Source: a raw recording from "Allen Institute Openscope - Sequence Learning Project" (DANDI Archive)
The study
Head-fixed mice on a wheel passively watch three 2 s natural movie clips (A, B, C) before, during and after training on the fixed order A-B-C, with two-photon imaging of four visual cortical areas at two depths each. The collection was made to ask whether cortical neurons come to predict a learned sequence, and whether several areas share this.

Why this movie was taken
One excerpt of many, not chosen for its content. Awake female mouse 688425 (Cux2-CreERT2;Camk2a-tTA;Ai93), after three training sessions, sees clips and grey screen in random order, 48 min into the session. Primary visual cortex, 175 µm deep; GCaMP6f in upper-layer excitatory neurons brightens when a cell fires. Left: fluorescence. Right: dF/F against each pixel's median in this clip, 0 to +90%; speckle is noise. 142 frames, about 0.42 s apart (4 raw frames averaged), 0-59.32 s; pixels 1.21 µm; single plane, smoothed, motion-corrected by the authors. Onsets (s): A 2.8, 6.8, 26.8, 28.8, 30.8; B 0.8, 14.8, 20.8, 24.8, 36.8, 38.8, 48.8, 50.8; C -1.2, 4.8, 10.8, 34.8, 40.8, 42.8, 44.8, 46.8, 54.8; grey 8.8, 12.8, 16.8, 18.8, 22.8, 32.8, 52.8, 56.8, 58.8. Running (3 s means) 14-22 cm/s, except 3-11 during 39-51 s.

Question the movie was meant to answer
Which cells change brightness, when, and is there any relation to clip, grey screen or running?

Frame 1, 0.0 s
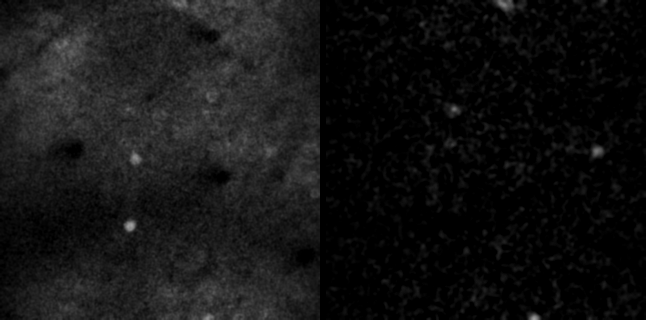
These are excitatory neurons of upper layer 2/3 in mouse primary visual cortex. They receive visual input through layer 4 and from neighbours, along with feedback and neuromodulatory input that varies with locomotion. When a cell spikes, calcium enters and GCaMP6f brightens, then fades over several hundred milliseconds, so each flash is a delayed, smoothed readout of firing. After training on A-B-C, the mouse now sees the clips and grey screen in random order, which can help separate responses to a clip's content from effects of order or running.

Clip C has been on for 1.2 s, the mouse is running, and activity is sparse. Only about four cells stand clearly above their clip median: one at each of two opposite field edges, one just above the centre and one to the right, with a fainter candidate near the centre. Sparse firing is typical of this layer, and one frame cannot tie these cells to C.

Two compact cells have the brightest raw fluorescence, perhaps from high indicator content or sustained calcium. Neither shows in dF/F, but that view hides anything below a cell's clip median, and the brightest one is well below its own, so it is probably in a low-calcium state. Other somata form faint rings, as expected when GCaMP is excluded from the nucleus, within diffuse neuropil. The unlabelled dark gaps are probably blood vessels, and the broad dim band may be the shadow of one at the surface.

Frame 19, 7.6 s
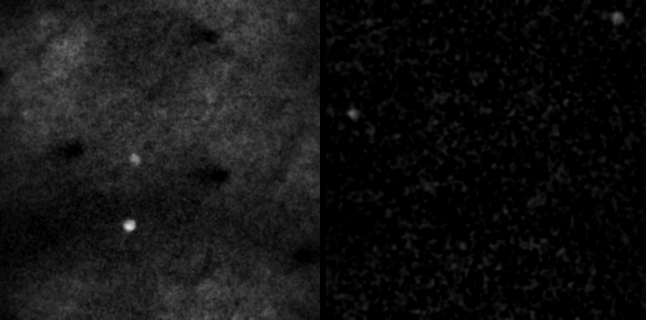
Different small groups of layer 2/3 neurons fire at different moments of the clips, and C already repeats a late sequence. In both Cs a lower-central cell is lit by about 1.5 s and two left-side cells, with one at the left edge, by 1.6-2.0 s; a top-edge cell and one just above the centre come slightly earlier. Drive by particular movie features is the likeliest cause, though chance remains possible after two presentations.

During B, a lower-left cell flashes about 0.5 s after onset, a cell on the right part of the top edge peaks at 1.3 s, and a right-edge cell is very bright by 1.7 s, when the first has nearly faded. Activity is faint in A. A left-side cell lit now, 0.8 s into A, was weakly lit about 1 s into the previous A.

A bottom-edge cell, silent 0.2 s before C, is bright 0.2 s into it and stays so for about a second, so C's onset is likelier than the end of A as its trigger. The brightest compact cell brightens by about a third at 7.6 s, with a thin process, while still below its clip median and so absent from dF/F. Sustained running alone does not explain such brief, cell-specific firing.

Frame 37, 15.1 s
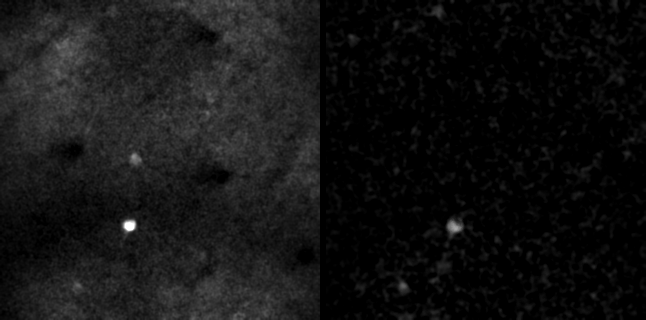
Layer 2/3 repeats its late-C group and otherwise keeps recruiting small new ones. Several upper-left cells flash 1.2 s into A, and two other cells are lit at its end, at 8.8 s. In the third C, the central cell flashes strongly at 0.6 s, as it did more weakly in the second. By 1.8 s it has faded and the left-side pair, left-edge and lower-central cells are lit, at their phase in the first two Cs. Because C has now followed A and grey, drive by its content gains support.

The field falls nearly silent 1.3 s into grey, as expected when pattern contrast disappears while running continues, but the brightest compact cell does not. At 9.7 s, 0.9 s into grey, it brightens by about 40% in raw fluorescence with a thin process, probably a dendrite, while still below its clip median. In the next grey it fires harder, at 13.9 s, 1.1 s in. Its dF/F rise is first a ring, then more filled by 15.1 s, perhaps as nuclear calcium lags the cytosol. It was already up before B began, so B did not start this event; internal drive or a delayed response to the end of the clip is possible. The lower-left cell is weakly lit 0.3 s into B.

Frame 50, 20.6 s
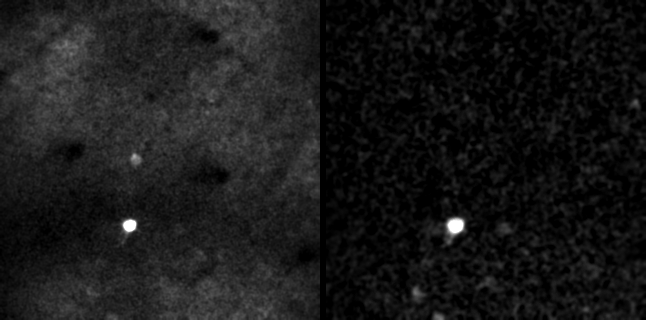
The brightest compact cell now looks like one that fires on grey. Its earlier event fades through B and is back near its clip median at 16.8 s; 0.9 s into grey it lights again, soma rim and process first, then climbs in steps until 20.6 s, across two back-to-back grey periods. A climb of about 3 s is much slower than GCaMP6f's rise, so the cell probably keeps firing, and the soma's late filling again fits slow nuclear calcium. It has now risen in every grey so far. Cells suppressed by contrast are known in mouse primary visual cortex (PMC6119723), and removal of clip-driven inhibition could explain this one, although it also brightened once in A. Running was sustained across B and grey, so it alone is a poor explanation.

Other neurons fire briefly: the lower-left cell peaks 0.8 s into B, the right-edge cell is bright as B ends, both as in the first B, and an upper-left cell flashes 0.9 s into grey, possibly an offset response. A further cell flashes weakly at 19.8 s. At 20.2-20.6 s, still in grey, diffuse fluorescence rises across the field to about its level during clips, so neuropil activity can rise without a clip, perhaps through a change in internal state.

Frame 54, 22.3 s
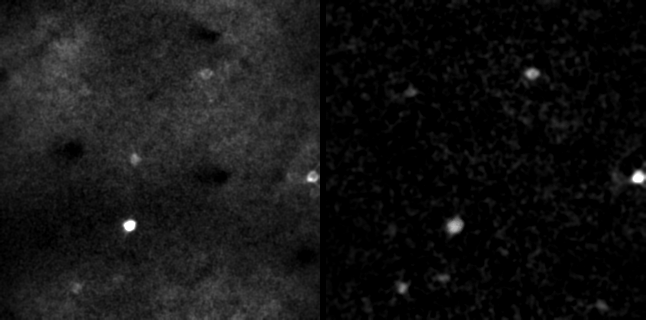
Clip B again coincides with a handover. The grey-active compact cell probably stops firing while cells at the lower left and right edge fire in turn. The compact cell's dF/F is still high 0.7 s into B, then falls clearly by 1.5 s, and its short process dims before the soma. The process probably clears calcium quickly, while a lingering nuclear signal keeps the soma bright, so firing may have stopped or slowed near B onset. This is the second time it has faded during B, which fits suppression by the clip, though slow calcium decay after a burst would look much the same.

The lower-left cell flashes by 0.7 s and is fading by 1.5 s, when the right-edge cell is bright as a ring and an upper cell is weaker. The same lower-left-then-right-edge order occurred in both earlier Bs. The first of those followed C, the second one grey, and this one two greys, so successive features within B explain the order better than recovery from grey or steady running. The diffuse rise that began late in grey persists into B, so B cannot have started it.

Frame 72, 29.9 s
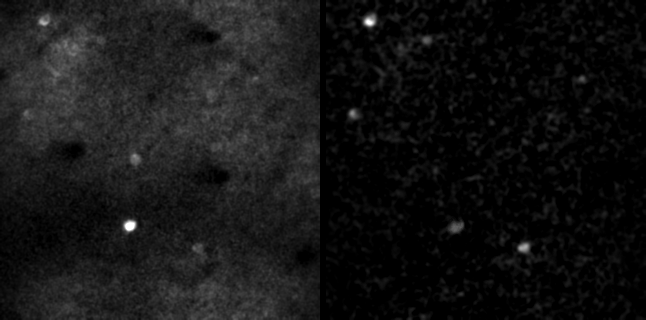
Grey and B again recruit different layer 2/3 cells. The grey-active compact cell, fading late in B, surges by 0.8 s into the next grey, supporting excitation on removal of the clip. It is already dimmer around the following B's onset, too early for B to have caused the decline. Its grey response can therefore be transient, and its fading in B need not all be suppression.

In this B the lower-left cell fires by 0.9 s. At 1.3 s a different right-edge cell, about 20 µm from the usual one, is very bright, and the usual late-B cell joins only by 1.7 s, its phase in every B so far. So that neuron's timing is stable, while its neighbour's participation varies. The first B followed C and the later three grey, which makes a response tied to grey ending unlikely.

The field is nearly silent 0.5 s into A. By 1.1 s into its immediate repeat, upper-left, left-side and lower-central cells are lit; the same cells fired at this phase of an earlier A. The compact cell also rises around the switch between these two As, so it is not strictly grey-only. Running stays sustained throughout.

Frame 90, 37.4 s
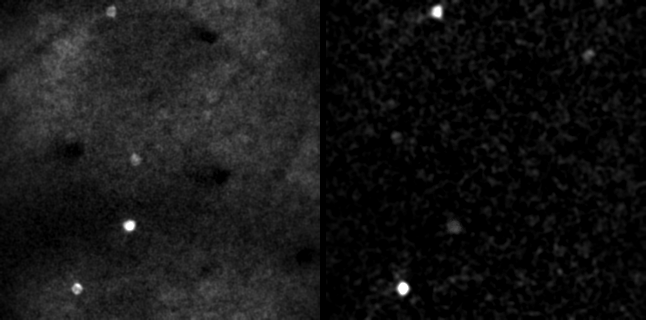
Clip and grey responses now separate more clearly. The grey-active compact cell is near its clip median late in A, starts up at the switch to grey and is well up by 0.4 s. It then steps up again, with its process, at the switch to C, and fades through C and into B. This repeats its excitation after clip removal and extends the fading beyond B, though calcium decay after a burst would look similar to suppression.

Clip C repeats its own order for a fourth time. The central cell is bright at 0.5 s, and the lower-central, left-edge and left-side cells follow at 1.4-1.8 s, now after grey.

The lower-left cell flashes strongly 0.6 s into B, right after C, as it did in the first B, so features early in B remain its likely drive. A cell on the left part of the top edge fires with it, as it did once before, while the late right-edge cell is not evident at this early phase.

During A's immediate repeat, the left-side A cell is lit at 1.6 s but barely at 0.3 s, consistent with a later feature of A. The upper-left cell stays bright through both of these As, then fades in grey; it was silent in the A before them, so its drive is not fixed by A alone. Running remains sustained across these switches.

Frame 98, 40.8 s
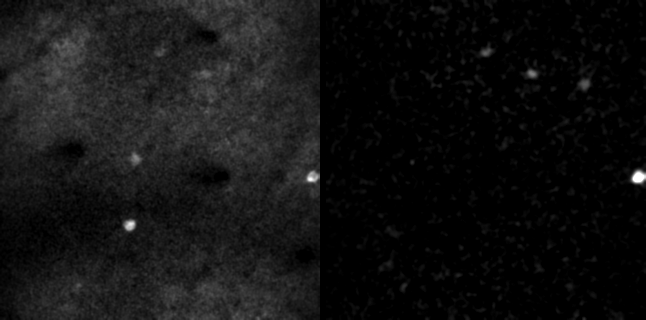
Clip B drives a reproducible succession of layer 2/3 cells. The lower-left and left top-edge cells, with a weaker upper-right one, flash 0.6 s into the first B, fade by its end, and flash again at 0.7 s into its immediate repeat. The right-edge cell and an upper cell follow later, weak at 1.5 s into the first B and stronger at 1.6 s into the second. With no grey before the repeat, this order points to successive features of B rather than recovery from grey.

Timing is more reliable than gain. The right-edge cell is only moderately up in the first B but very bright in the second, still so at C's onset, too early for C to be the cause. Another upper cell, silent in every earlier B, fires midway through the repeat. Running slows to about 10 cm/s around this repeat, yet the lower-left cell remains strong, so fast running does not gate it; state or intrinsic variability might explain the right-edge difference. The grey-active compact cell keeps sinking, and by the end of the repeat it is below its clip median, consistent with no drive from B.

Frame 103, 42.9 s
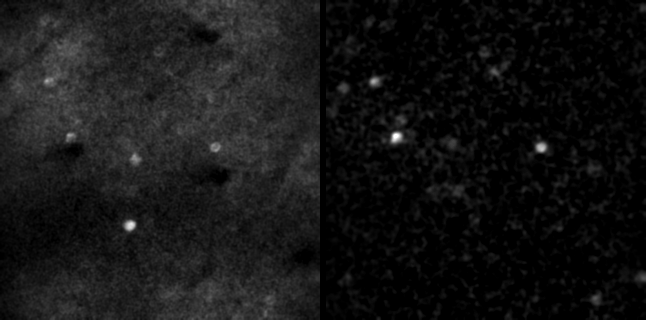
Clip C replaces the late-B group and recruits its own succession of layer 2/3 cells. The right-edge cell drops sharply by 0.4 s into C and is nearly gone by 0.9 s, as GCaMP6f should do once firing stops. An upper cell, fading since mid-B, fires afresh and peaks at 0.4 s with the central cell, which has fired early in each earlier C sampled at that phase.

An upper-left cell then flashes at 0.9 s and is nearly gone by 1.3 s, when the field is quiet. A second cell farther left, about 25 µm away, peaks at 1.7 s along with the lower-central cell, before one of the left-side pair and a central-right cell light by 0.1 s into C's repeat, probably too early for the repeat to drive them.

The lower-central and left-side cells keep the late-C phase they had during fast running, so the core of the succession does not require it. Membership has changed, however: both upper-left cells were silent in the four earlier Cs and join only now, as running slows to a few cm/s. State is a possible cause, but one C cannot show it. The grey-active compact cell stays dim, below its clip median.

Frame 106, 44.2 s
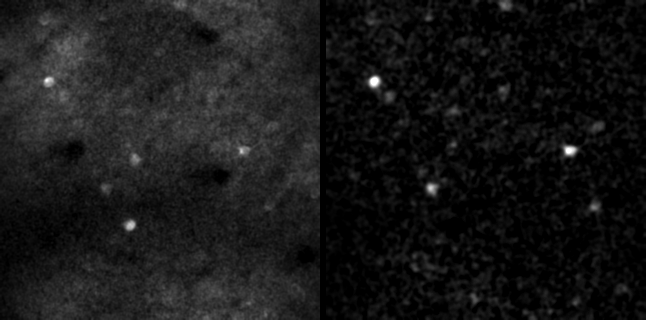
Layer 2/3 replays much of its clip C succession during C's immediate repeat. The left-side and central-right cells lit at the switch dim by 0.5 s, the left-side one more gradually, so the repeat did not sustain them. By then the upper cell and the central cell are up again, as at 0.4 s into the first C. The upper-left cell starts rising at 0.5 s and peaks near 1.0 s, close to its earlier flash, alongside an upper-central cell.

By 1.4 s both have faded, and the cell farther left, a right-side cell and the lower-central cell are lit. In the first C the farther-left cell was still faint at 1.3 s and peaked at 1.7 s, so timing varies somewhat from trial to trial, despite running being slow in both. The right-side cell is a newcomer.

The first C followed B, as in training, whereas this one followed C, and earlier Cs followed A or grey. The central cell fired at 0.4-0.7 s in all of those it was sampled in, which favors drive by clip content over learned position. The grey-active compact cell stays dim.

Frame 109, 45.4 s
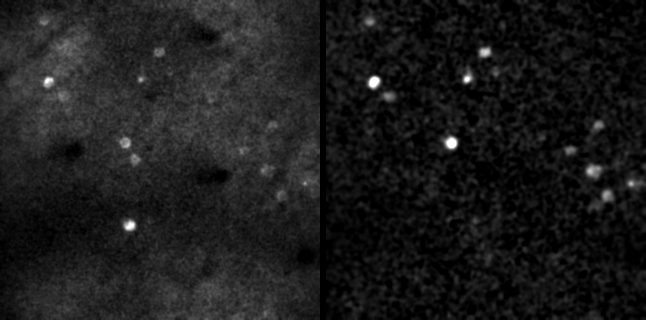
Clip C drives much the same early handover a third time in a row, now across its second immediate repeat. The right-side cell of late C declines from 1.4 s; the lower-central one peaks at 1.8 s and then falls. Another right-side cell starts rising by 1.8 s into the ending clip, peaks 0.2 s into the next and drops by 0.6 s. It began before the new onset, but it was not clearly lit at the two previous C endings, so a late-C feature is unproven as its drive.

The central and upper cells climb at 0.2 s and are stronger at 0.6 s, near their phase in the previous two Cs, in support of drive by content rather than learned order. The cell farther left dims at 0.2 s and brightens again at 0.6 s, so besides its late-C firing it probably has other or internal drive. Two more right-side cells join at 0.6 s.

The grey-active compact cell is not silent: 0.2 s into this C it brightens by about 30% in raw fluorescence, soma rim included, from so low a level that dF/F hardly shows it. Diffuse fluorescence also climbs across the field to its highest so far, so a shared rise in drive or arousal may have reached many cells at once. Running remains slow.

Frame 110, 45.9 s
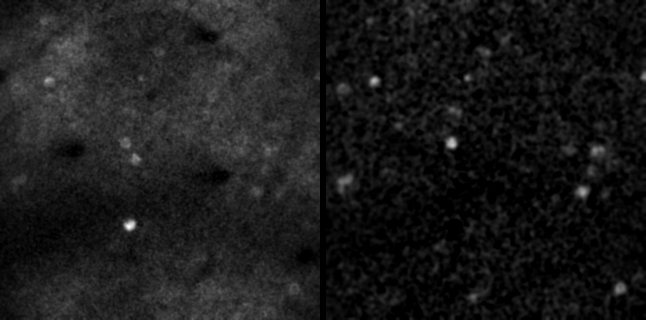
Clip C again moves activity from one small layer 2/3 group to another, now 1.1 s into its third consecutive showing. The central cell has dimmed and the upper cells have fallen strongly, the uppermost to near its median. That drop within about 0.4 s fits GCaMP6f decay after firing has stopped or slowed, and matches their early phase in the previous two Cs.

On the right side, the cells lit at 0.6 s fade while two different neighbours rise beside them. Cells this close therefore fire at different moments of the clip, consistent with the intermixed tuning known in mouse visual cortex. One of these two was also lit 1.2 s into the very first C, so it probably follows a mid-C feature. A left-edge cell and a lower-right cell also join, more weakly.

On the upper left, two cells about 25 µm apart behave differently. The one that flashed at 0.9-1.0 s in the last two Cs was weaker this time, highest at 0.6 s and already gone. The one farther left, bright at 0.6 s, is falling but still lit. Running remains slow, and the grey-active compact cell is decaying from its small event at the start of this clip.

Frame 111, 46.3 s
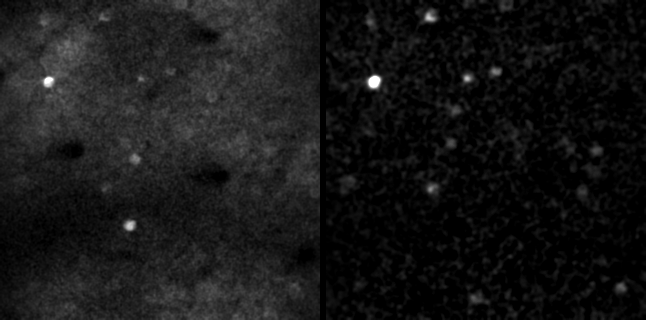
Late in clip C, one layer 2/3 neuron on the upper left fires hard while the earlier group falls silent. At 1.1 s into C this cell was only moderately bright. By 1.5 s it reaches the top of the dF/F scale and rivals the grey-active compact cell in raw fluorescence, so it has probably fired a fresh burst of spikes. A faint process above its soma may be a dendrite filling with calcium.

This is the cell farther left that was also lit at 1.4-1.7 s in the last two Cs, so its late-C drive is supported, on top of the firing it showed early in this clip.

The central, left-edge and right-side cells fade, while left top-edge, upper-central and lower-central cells rise. The lower-central one keeps the late phase it has had in every C so far. Running remains slow, so strong firing does not need fast locomotion. The bursting cell was in fact silent at this phase in the four earlier Cs, all during fast running. Its recruitment thus coincides with the slow bout, but also with C being repeated back to back, and these cannot be told apart here.

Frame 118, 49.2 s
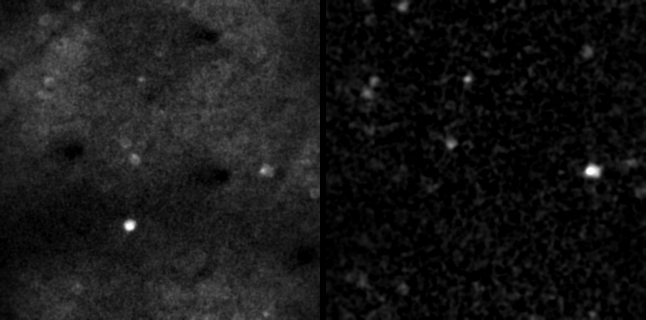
Clip C again drives its late group of layer 2/3 cells, now in a fourth consecutive showing. The upper-left cell decays across the switch, is dim 1.2 s into C, then surges to the top of the dF/F scale by 1.6 s, as it did at 1.5 s last time. So the new burst is not lingering calcium. The left top-edge and lower-central cells return with it, and a left-side cell follows by 1.9-2.0 s in both showings. Such matched timing makes late-C features the likeliest drive.

Earlier phases repeat too: the central cell is bright at 0.3 s and brighter at 0.7 s, and the same two right-side cells are lit at 1.2 s as at 1.1 s last time. Gain varies, with the lower-central cell stronger and the upper-central ones weaker. The other left-side cell of earlier Cs has faded from the sequence over these repeats.

Another right-side cell, lit 0.3 s into C, rises at the switch to B and is very bright 0.4 s later. It may respond to transitions, though it began almost too early for B. The grey-active compact cell also brightens at this switch, by about a quarter in raw fluorescence, still near or below its clip median, so it can fire outside grey. B's lower-left cell is at most faint so far. Running stays slow.

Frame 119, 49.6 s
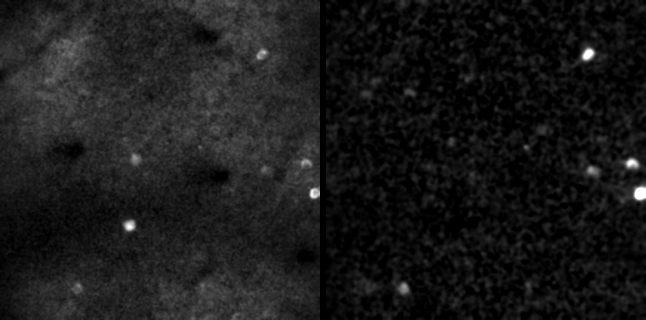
Clip B, 0.8 s in, now drives its own layer 2/3 group as the late-C cells fall silent. The upper-right cell, only faintly up at 0.4 s, jumps to the top of the dF/F scale, and a thin process beside it, probably a dendrite, lights faintly as well. Two cells at the right edge rise just as fast, appearing as a ring and a crescent in raw fluorescence, which fits calcium signal in the cytosol around a GCaMP-poor nucleus. Such a steep rise suggests short bursts of spikes.

The lower-left cell is up again near its usual phase, though weaker than in the previous two Bs, while the upper-right cell is stronger. Gain therefore differs between cells, so one shared state change is unlikely. Neither right-edge cell is the usual late-B neuron, which lies between them and is still quiet. The lower of the two fired strongly in one earlier B, near 1 s, and its upper neighbour joins clearly for the first time.

The right-side cell that flared at 0.4 s is already fading although B continues, so its drive was brief. Running is still slow, and the grey-active cell's small event at the switch is decaying.

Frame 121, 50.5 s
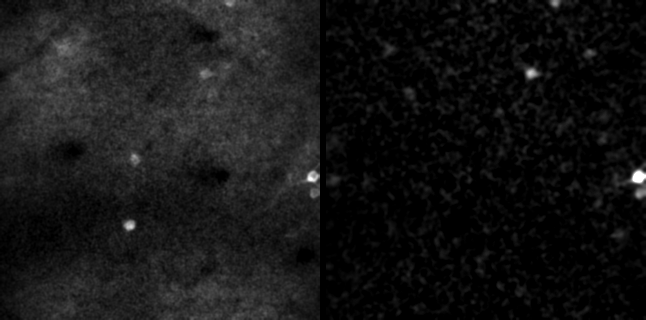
Clip B again passes activity from its early group to a late pair of layer 2/3 cells. The upper-right and lower-left cells, strong or clearly up at 0.8 s, fade by 1.3 s, the lower-left nearly to its median, and the two right-edge cells decay too, at different rates. By 1.7 s a third right-edge cell, lying between those two, has jumped from no clear signal to the top of the dF/F scale. Thin processes beside it light as well, probably dendrites, suggesting a strong burst.

An upper cell rises with it, as in every earlier B. This third neuron is the late-B cell, firing at 1.5-1.9 s in each showing. B has followed C, one grey, two greys and B, which favors a late-B feature over learned order.

A cell on the right part of the top edge peaks near 1.3 s. It is not the left top-edge cell that fired at 0.6-0.7 s in two earlier Bs; it lit at 1.2-1.5 s in several of them, so it marks a middle phase of B, although with variable gain. Running remains slow, and the grey-active cell shows no new rise.

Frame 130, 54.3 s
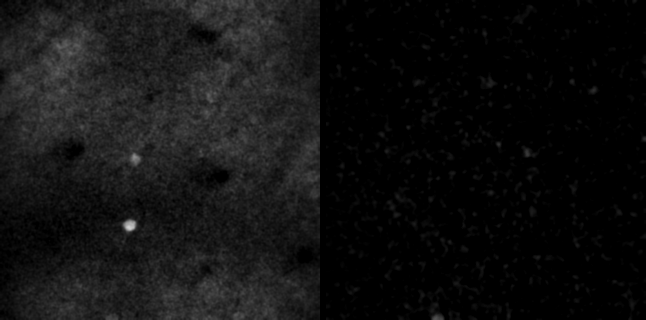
Clip B drives its succession again in an immediate repeat, then layer 2/3 falls almost silent as grey takes over. The right-edge late-B neuron drops sharply by 0.5 s into B, when the lower-left cell is already up. That cell peaks near 0.9 s, stronger than in the previous B, while the upper-right cell is weaker, so gain again varies from cell to cell. The lower right-edge neighbour then brightens, and the right-hand top-edge cell is at the top of the scale by 1.4 s, its usual middle phase. The late-B right-edge and upper cells fire again at 1.8 s and are only modestly lit 0.2 s into grey, as residue.

By 1.1 s into grey almost nothing is lit, although running has resumed, so running alone does not drive these cells. The grey-active compact cell does not surge as it did after an earlier B. By 1.5 s its rim brightens by about a fifth and a thin process appears, too little from its low level to register in dF/F. Its grey response is therefore beginning late this time. A bottom-edge cell is also weakly lit late in grey, possibly spontaneously.

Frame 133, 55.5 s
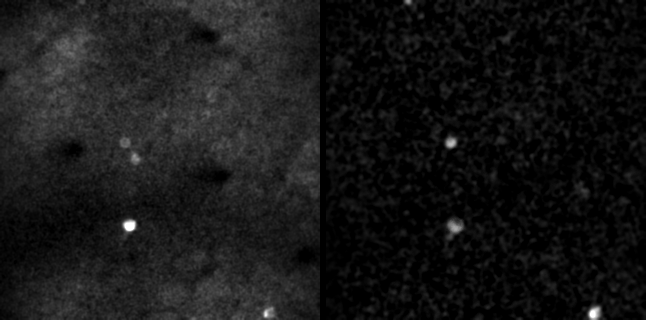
The grey-active compact cell bursts, but late. After a slight start at 1.5 s into grey, its soma rim and several radiating dendrites light together by 1.9 s, at about C's onset and probably too early for C to be the cause. Its response across greys thus varies in latency, from near the switch to nearly 2 s, which fits internally driven firing during grey better than a fixed offset response. In C the dendrites dim within 0.4 s while the soma fills and then fades more slowly, as expected if thin processes clear calcium faster than the nucleus. Decay alone could explain this fading.

Clip C then recruits its own cells. A bottom-edge neuron on the right is very bright by 0.3 s, as it was early in the second C, though it was weak in the Cs between. The central cell, ring-shaped here, rises from 0.3 to 0.7 s, its phase in every C. Diffuse dF/F also increases across the field, suggesting that clip-driven neuropil activity returns after grey.

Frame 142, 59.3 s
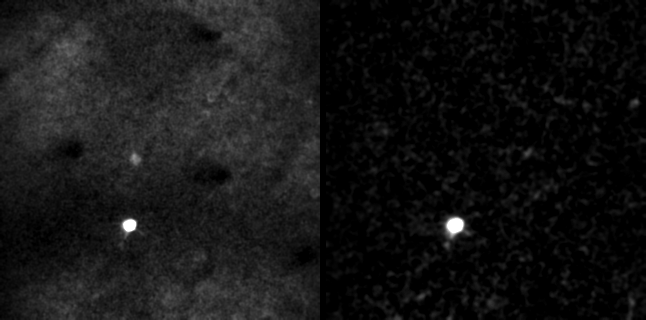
Clip C ends with its late layer 2/3 group, and then grey leaves the grey-active compact cell almost alone in firing strongly. The early-C central and bottom-edge cells have faded by 1.6 s into C, when a right-side cell is lit. Two left-side cells and one at the left edge follow at 2.0 s, the same neurons that closed the Cs seen during fast running at the start. The upper-left cell that surged late in the four back-to-back Cs is silent, as it was before them. So the membership of late C has returned toward its earlier form now that running is fast and C is no longer repeated. These cells are nearly silent 0.4 s into grey.

The compact cell fades throughout C, recovers weakly by 0.4 s into grey, and climbs in two steps until its soma and dendrites are very bright 2.1 s later than grey began, at the start of a second grey. The dendrites dim 0.4 s later while the soma stays bright, again suggesting faster calcium clearance in thin processes. This resembles its climb across the earlier paired greys. Grey probably releases the cell from clip-driven inhibition, with internal input setting when it bursts, which fits its variable latency. Running is sustained in both conditions, so it cannot alone explain the contrast.

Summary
Upper layer 2/3 excitatory neurons in this patch fire sparsely, in small groups that hand over within each 2 s clip. Firing admits calcium and brightens GCaMP6f, which fades within about a second, so most flashes mark brief bursts. In every B a lower-left cell fires at 0.6-0.9 s and a right-edge cell, with an upper one, at 1.5-1.9 s; a right-hand top-edge cell often fires between them. In C a central cell fires at 0.4-0.7 s and a lower-central cell late, usually with left-side cells (0.4-0.8, 6.3-6.7, 12.6, 36.2-36.6, 56.8 s). A left-side cell recurs weakly in A. These orders fit drive by successive movie features, relayed through layer 4 and local circuits. Grey leaves the field mostly quiet, except for the brightest compact cell, which brightens in every grey, from near the switch to 1.9 s after it, and then fades during clips.

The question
Largely answered for clips and grey, less so for running. B and C responses kept their phase whether the clip followed A, B, C or grey as sampled, favouring content over learned order. The compact cell's rim brightened by over 10% in 14 of 40 grey frames but 7 of 102 clip frames (for example 7.6, 45.0, 48.8 s), so its grey preference is strong, not absolute. Small events at its low baseline, as at 9.7 s, barely show in dF/F. Running alone does not gate the core sequences, which persisted at 39-51 s. Membership of C did change then: two upper-left cells and several right-side cells fired only in that block of four Cs, while one left-side cell weakened. Slow running and back-to-back repetition coincide there. In a recording three days earlier of the same field, some of these extra cells fired in C during fast running, so slow running is not required.

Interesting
1. The grey-active cell has a high baseline and a filled soma, unlike the ring-shaped cells. It could be contrast-suppressed, a class reported in mouse V1 (PMC6119723), or have nuclear GCaMP and altered physiology. Its grey preference recurs in the earlier recording (10 of 40 grey frames against 6 of 101 clip frames), so it is fairly secure; the cause is not. Randomised contrasts and grey durations, with targeted electrical recording, would test it.

2. Its dendrites light with the soma rim and dim first (54.7-55.5, 58.9-59.3 s). Thin processes probably clear calcium faster than the nucleus; delayed nuclear rises occur in cultured hippocampal neurons (PMC9795003). I am fairly sure of the order. Faster volumetric imaging during evoked spikes would test it.

3. Phase is steadier than gain: at 49.6 s the upper-right cell was stronger and the lower-left weaker than before. Mouse V1 movie responses are likewise stable in time but unstable in gain across weeks (PMC8397750). Local adaptation or private variability fits better than one shared state. Many repeats at matched running speeds, with pupil tracking, could separate these.

